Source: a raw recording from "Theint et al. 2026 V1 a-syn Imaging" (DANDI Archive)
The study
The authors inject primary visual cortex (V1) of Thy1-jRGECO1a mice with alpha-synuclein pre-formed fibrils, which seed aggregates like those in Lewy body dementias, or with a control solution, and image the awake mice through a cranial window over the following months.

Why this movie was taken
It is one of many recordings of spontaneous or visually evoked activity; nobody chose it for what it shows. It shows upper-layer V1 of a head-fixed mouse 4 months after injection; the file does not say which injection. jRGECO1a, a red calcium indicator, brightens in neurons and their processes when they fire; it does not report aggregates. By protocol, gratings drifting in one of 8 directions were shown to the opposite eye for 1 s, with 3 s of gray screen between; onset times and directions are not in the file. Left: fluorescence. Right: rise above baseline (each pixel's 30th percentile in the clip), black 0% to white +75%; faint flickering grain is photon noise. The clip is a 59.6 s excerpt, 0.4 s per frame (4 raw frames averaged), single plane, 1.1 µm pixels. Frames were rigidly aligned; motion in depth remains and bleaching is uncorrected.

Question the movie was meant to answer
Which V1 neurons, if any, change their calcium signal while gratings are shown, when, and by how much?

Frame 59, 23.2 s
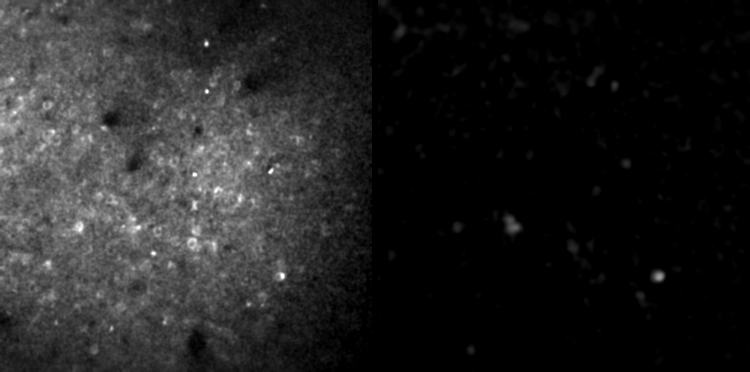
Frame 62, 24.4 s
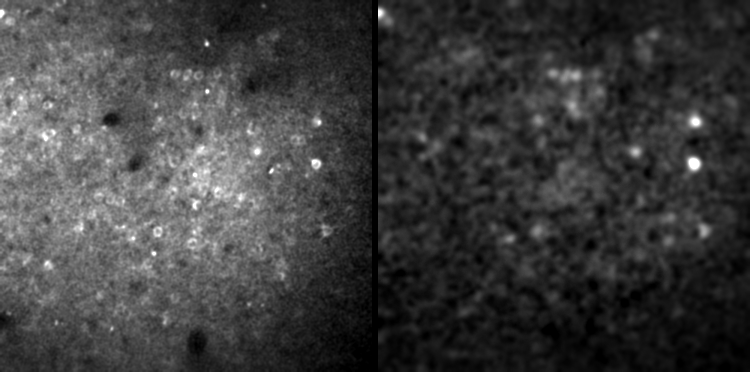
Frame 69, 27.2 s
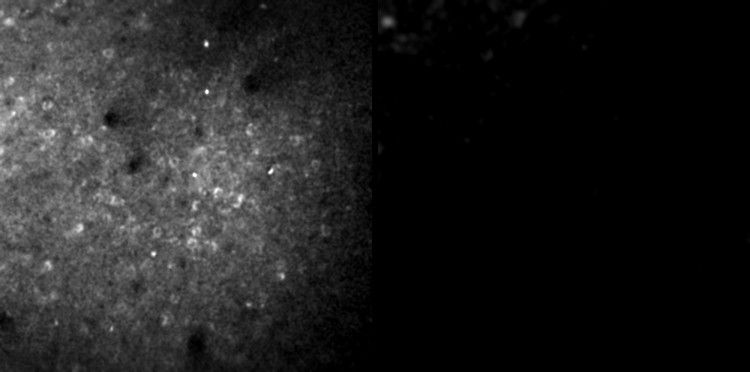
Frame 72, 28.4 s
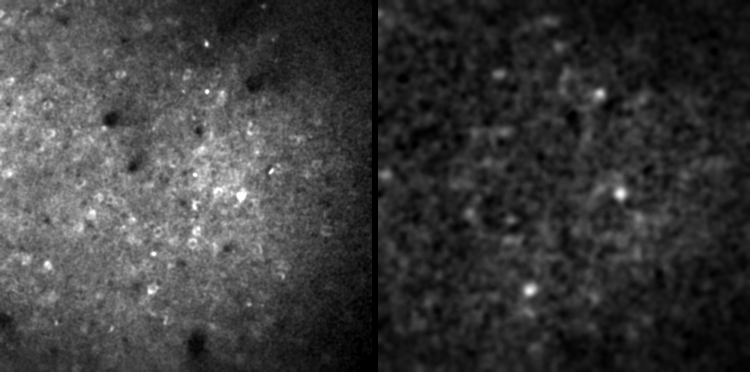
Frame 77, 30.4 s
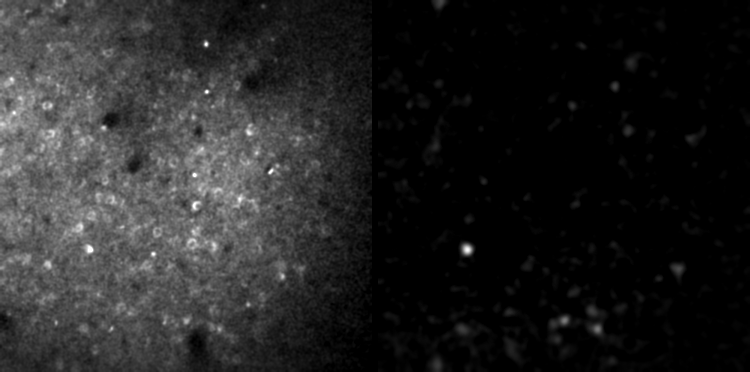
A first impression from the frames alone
The same small group of neurons recurs in the lulls, when almost every other cell is below baseline. Frames: at least three somata standing out in the 23.2 s lull appear at the same places in the 47.6 s lull. One of them, left of the ring-shaped neuron, is also up at 38.8-39.2 and 43.6-44.0 s. The ring-shaped neuron's neighbour is up at 19.6, 38.8-39.2, 47.2 and 55.2 s, all in or near lulls. The notes treat one or two such cells singly; the repeated membership is the new point. Inference: these cells may be released from inhibition, prefer the gray screen, or give a delayed offset response while the network is suppressed. The main rival is that each lull includes the same small depth shift, which brings the same cells into focus.

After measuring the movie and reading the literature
A few visual neurons fire after gratings end
Just after each moving-stripe pattern should have ended, when most of the imaged patch of mouse visual cortex dims, about 8 of 153 cells tend to brighten on some trials; this is most simply ordinary "off" or between-stimulus activity, though the stimulus times are inferred and a small focus change could not be fully excluded.

Two things limit this result. The grating times are inferred, and the recurrence of cells across the darkest frames vanishes (45 pairs against 45.3) when my depth proxy is regressed out. That proxy is almost the dimming itself (r=-0.89), so the test cannot separate focus from darkness.

The field brightens and dims every 4.0 s, the period of the protocol. Of 153 cells, 49 prefer 1.6-2.4 s of the cycle; I infer that the grating is on then. Neuropil falls at 2.8-3.6 s. These are the first reader's lulls.

The named cells are there: A, N and C rise 20-50% in uncorrected fluorescence while their surroundings dim. Two other matches between 23.2 and 47.6 s are vessels. The same cells top the darkest frames more than chance (77 pairs against 54, P=0.018; non-cell regions 51 against 53), but similar tests give mixed results elsewhere, including one false positive in non-cell regions. They are not one group. N, E and B rise together, C is unrelated to N, and A exceeds threshold in the grating window on 8 trials as well as in the lull on 10.

Eight of 153 cells prefer the lull after neuropil regression (P=0.017); non-cell regions do not (2, P=0.40). With the same fixed window, 2 of 3 other grating movies show an excess (3/57, 4/85; the third 3/120, P=0.136) and 0 of 2 black-screen movies do. Uncorrected traces show no excess in any movie, and no single cell survives correction for 153 tests. N responds in 5 of 15 lulls and never above threshold in the grating window, but its preference and E's are confined to the last 7 trials, which suits a change of state as well as stimulus tuning. N's trials share no grating pattern (P=0.28).

A depth shift remains possible for some cells, A more than N. Around N the structure is unchanged at its events and the neighbouring ring cell does not brighten with it. Averaging and alignment cannot place events in one phase, but the right panel's black cut-off exaggerates how alone these cells look.

The best reading, at about 0.55, is ordinary offset or gray-period activity in a sparse minority, with co-firing that may reflect state. Release from inhibition is untested. Interstimulus-tuned neurons are already illustrated in mouse V1 (PMC8376248); little is left as new. The source paper could not be opened, and the injection is unknown, so nothing here bears on alpha-synuclein. Stimulus times and a z-stack would settle it.

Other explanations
1. State- or locomotion-linked co-active ensemble, mostly late in the clip: about 0.25, may coexist. For: 7 lull-preferring cells co-vary across trials (r=0.51 vs 0.03 in variance-matched sets, 0 of 3000 as high; 0.36 without N, E, B); N and E lull preference confined to trials 8-14. Against: N's four largest event groups are all at 2.8-3.6 s. The A-N-B-E test (0.55, P=0.001) used cells picked from their visible co-firing and is circular.
2. Recurrent small depth shift: about 0.1, not excluded. For: a held-out structural axis separates lulls (d' 1.8), and regressing it abolishes membership recurrence. A's correlation with it is 0.34, N's 0.24; local structure near A falls at frame 119 (0.79 vs 0.85). Against: the axis is confounded with dimming (r=-0.89); lull-cell count survives it; whole-field similarity 0.747 vs 0.754; local structure around N is 0.85-0.89 at events vs 0.88, and the ring cell does not rise with N (r=-0.39).
3. Neuropil-correction bias for the population count: about 0.1. For: raw test null. Against: non-cell ROIs in the main movie show no excess. It cannot make the 20-50% raw events.
4. Release from inhibition or rebound: mechanism, not separable here.
5. Light leak causing the lull: unlikely, dimming scales with brightness (ratio 1.18-1.23).
PROCESSING: averaging 4 raw frames blurs timing to 0.4 s but cannot place events in one phase; rigid alignment leaves about 0.2 px. The right panel's per-pixel 30th percentile plus black cut-off at 0% exaggerates the contrast of few cells in a black field; the events survive in the left panel. The excerpt is 15 of about 37 cycles (150 s at 10 Hz), so late clustering and trial counts could be sampling.

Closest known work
Nearest: PMC8376248 (opened, passages): awake mouse V1 layer 2/3, drifting gratings with static screen between; a supplementary caption shades neurons 'tuned to the interstimulus periods', and recurring ensembles are described. Same: a minority prefers the gaps, and groups recur. Differs: GCaMP example, one direction, 2 s gratings. Left over here: coincidence with the neuropil dip, a detail rather than a new phenomenon; I did not establish that it is unreported.
PMC4537103 (opened, passages): late rebound after brief grating flashes; calls OFF responses well known; late response not evident for flashes over 200 ms, unlike 1 s gratings.
PMC5519560 (opened, passages): neuropil strongly grating-driven; no post-offset dip in passages read.
PMC10684504 (opened, passages): gray-screen vs grating patterns; no offset cells in passages read.
PMC7591255 (abstract only): VIP cells suppressed by some stimuli; cell type unknown here.

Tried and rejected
Instantaneous steps or scan bands: no sharp edges. Absolute-threshold overlap: dominated by low activity in lulls. Local-background subtraction: 12/153 lull cells, replaced by regression, 8/153. Bright puncta as reference: mostly clipped. Pattern similarity for direction: null, but weak with 15 trials. Recurrence in other movies is not specific: P=0.25, 0.02, 0.016 in grating movies, 0.05 and 0.86 in the dark, and non-cell ROIs give P=0.0045 in one dark movie, so I do not rest the claim on it. Windows were set from mean fluorescence, except the later window for other3, now replaced by a fixed one.

